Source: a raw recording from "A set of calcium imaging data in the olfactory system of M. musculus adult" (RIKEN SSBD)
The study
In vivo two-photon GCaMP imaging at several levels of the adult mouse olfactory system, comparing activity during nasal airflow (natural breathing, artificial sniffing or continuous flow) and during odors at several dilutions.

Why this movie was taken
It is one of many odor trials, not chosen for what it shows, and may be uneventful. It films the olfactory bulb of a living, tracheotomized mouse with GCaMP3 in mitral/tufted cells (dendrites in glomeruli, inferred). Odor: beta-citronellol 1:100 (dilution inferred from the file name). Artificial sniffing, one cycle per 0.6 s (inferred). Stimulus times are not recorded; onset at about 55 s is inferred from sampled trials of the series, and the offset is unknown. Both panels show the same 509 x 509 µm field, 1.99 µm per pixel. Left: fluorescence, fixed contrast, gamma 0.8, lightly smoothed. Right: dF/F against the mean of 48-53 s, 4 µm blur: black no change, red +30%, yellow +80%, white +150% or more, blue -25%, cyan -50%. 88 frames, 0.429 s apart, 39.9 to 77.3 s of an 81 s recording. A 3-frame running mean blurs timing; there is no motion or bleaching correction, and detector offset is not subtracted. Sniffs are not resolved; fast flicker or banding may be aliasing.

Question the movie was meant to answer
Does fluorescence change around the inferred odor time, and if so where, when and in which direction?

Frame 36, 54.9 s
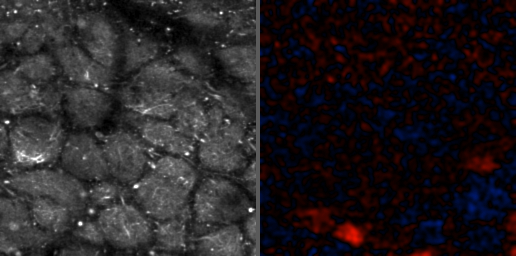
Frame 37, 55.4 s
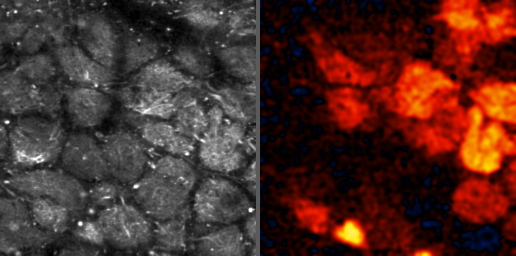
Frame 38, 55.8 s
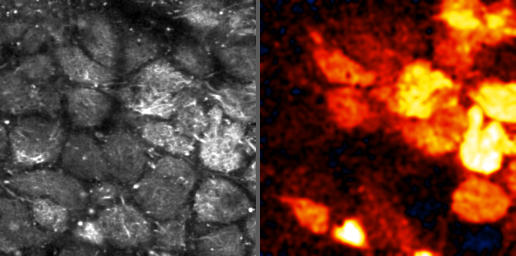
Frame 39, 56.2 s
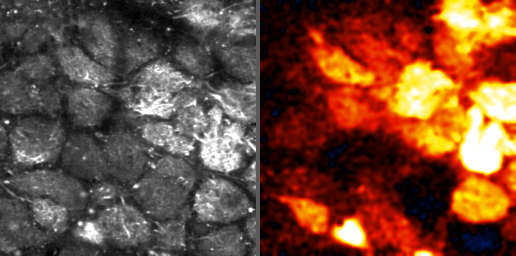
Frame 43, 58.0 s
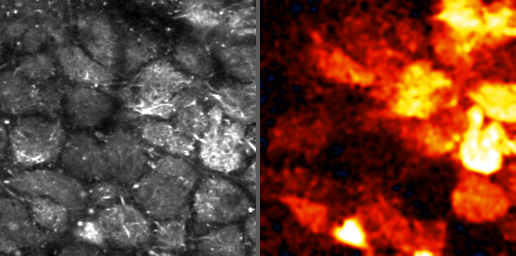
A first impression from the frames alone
One glomerulus may respond to odor onset as a single brief burst, hidden by the running mean. Seen: the rounded glomerulus reads about 25, 35, 40 and 15% at 55.4, 55.8, 56.2 and 56.7 s and is near reference by 57.5 s. Its elongated neighbour reads about 25, 40 and 60% and then fades slowly. Inference: if these values are undone as a plain 3-frame mean, the rounded tuft's unsmoothed course is roughly 75, 30, 15, 0%. That is a jump within one frame followed by decay at about indicator speed, as if only the first sniff or so drove it. The neighbour becomes a step that is then held. The notes call this a brief response; this reading makes it a pure onset detector. Candidate causes are fast receptor adaptation, presynaptic inhibition of the sensory terminals, or fast intraglomerular inhibition. The note values are rounded, so the unsmoothed numbers are rough.

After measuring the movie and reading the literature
One glomerulus fires only at odor onset
In a mouse smelling citronellol for about 12 seconds, 1 of 16 sampled active glomeruli in the olfactory bulb lit up for roughly the first one or two sniffs and then fell nearly silent while the other 15 stayed active longer, in all three trials filmed.

What could not be tested comes first: there are no unsmoothed frames, no sniff trace, no input imaging, no blank trial and no other odor or dose. Everything below rests on one field, presumably one animal, and three trials.

In that field, 1 of 16 sampled responding glomeruli behaves differently, in 3 of 3 trials. When citronellol arrives, at about 55.4 s, the rounded upper-left tuft brightens with its neighbours, then collapses within about a second while they fade slowly until about 67 s. The first reader's values match mine: 24, 34, 38, 16%. By 58-59 s the tuft retains 12-21% of its peak; the other 15 regions retain 53-91%.

The running mean widens a short event to three frames. It cannot turn a sustained response into a brief one. Noise statistics confirm the averaging. Undoing it gives a one-frame jump in the main movie, but a two-frame event in the other two trials, so the original 'jump within one frame' holds in 1 of 3. Burst fits favour 0.1-0.6 s in the main movie; trial 4 allows about 1.2 s; 1.8 s or longer fits worse in all three. The same fit prefers 8-12 s for two sustained neighbours. With 0.6 s sniffs this means one or two, an inference.

How silent the tuft becomes depends on correcting for surrounding light. Subtracting it leaves -3.3, 0.1 and -1.0% over about 58-66 s; without subtraction 2.3, 5.3 and 4.1% remains. The main value suggests slight over-subtraction. A small sustained component therefore stays possible. Movement, saturation, duplicated frames and spill-over do not explain the burst.

Other points against the first reading: the elongated neighbour is not a held step, since it overshoots and sags by almost half within about five seconds. Another glomerulus, lower right, also fades to 12-20% late in the odor, although slowly. 'Pure onset detector' is untested.

The cause is unseen. The nearest paper opened, PMC8059884, reports glutamate input to these dendrites with onset-only transients among glomeruli, stronger adaptation at the highest dose and matching calcium adaptation. Blocking glutamate receptors tends to reduce adaptation after the first inhalation (PMC8578712). Rapidly adapting sensory drive leads, and inhibition within the bulb is second; the movie cannot separate them.

The record does not describe this, and its paper was not found in the open collection. What is left as new is one clear, repeatable and unusually complete instance of a known response type. A dilution series with imaging of sensory input would be the next test.

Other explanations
1. Inhibition inside the bulb (intraglomerular feedforward or lateral), about 30%. For: the shut-off comes as neighbours peak; slight post-odor undershoot (-1 to -5%); PMC8474650 reports output dynamics not seen in input. Against: no consistent suppression below baseline during odor (-3.3% in main, about 0 in the others). PMC8059884 reports little evidence for MT suppression by lateral or feedforward inhibition. Untested here.
2. A smaller sustained response under a large onset peak, about 15%, overlapping the main reading. For: 2.3-5.3% remains without subtraction. Against: the surround strips hold a similar absolute level.
3. Gradual rise and fall over three or more sniffs, about 5%. Burst-only drive of 1.8 s or more fits worse in all three trials, but 1.2 s is nearly as good as the best in trial 4.
4. Motion, focus or scan seam, under 3%: shifts at most 0.55 px, sharp glomerular outline, three repeats.
5. Bleed-through from bright neighbours as the burst, under 3%: surround strips reach only 22-32 against 89-123 (dF x1000) and stay raised. It does explain most of the later plateau.
6. Valve transient or trace contaminant at opening that only this receptor detects, under 5%: no blank trial, so not excluded.
7. The running mean itself: it can widen a short event to three frames but cannot make a sustained response brief.

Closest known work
Nearest: PMC8059884 (opened), Moran et al. 2021, glutamate and calcium in mouse MT tufts. Same: temporal patterns to one odor differ among glomeruli and include 'transient increases that occurred immediately after odorant onset', robust over repeated presentations; high dose gives highly adapting responses; calcium follows glutamate. Left as new here: only the instance, i.e. citronellol and a near-complete silence for about 10 s while 15 sampled neighbours stay active longer.
PMC8578712 (opened): APV+NBQX tends to reduce adaptation after the first inhalation; bears on mechanism, other odors.
PMC8474650 (opened): M/T glomeruli differ in adaptation and show unusual output types; no onset-only class in the passages read.
PMC11908152 (opened): separates non-monotonic responses from rapid adaptation; different question.
PMC3610170 (opened): MTC calcium imaging, simple dynamics under anesthesia; the passages read do not describe this.
PMC3578271 (abstract only): juxtaglomerular neurons coding odorant onset; different cells.
PMC6397952 (abstract only): M/T selectivity for concentration change.
PMC6666444, Lecoq et al. 2009, peripheral adaptation at high concentration: cited by papers above, could not be opened.

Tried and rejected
- Motion or focus shift: registration at most 0.55 px.
- Saturation and duplicated frames: about 0.1% saturated, no duplicates.
- Bleed-through as the source of the burst: rejected by the surround strips, accepted for most of the later plateau.
- Slow multi-sniff response: rejected at 1.8 s and longer in all three trials; not separable from a burst at 1.2 s in trial 4.
- A fit that always returns short bursts: rejected, since the same fit prefers 8-12 s for two sustained neighbours, though a flat box fits those poorly because they sag.
- A second glomerulus of the same kind: none among the other 15 sampled regions; one, 'br', falls to 0.12-0.20 of peak late, but is still at 0.57-0.64 at 58-59 s.
- Order of onsets among glomeruli: not pursued, because row scan time and unknown sniff phase confound it.

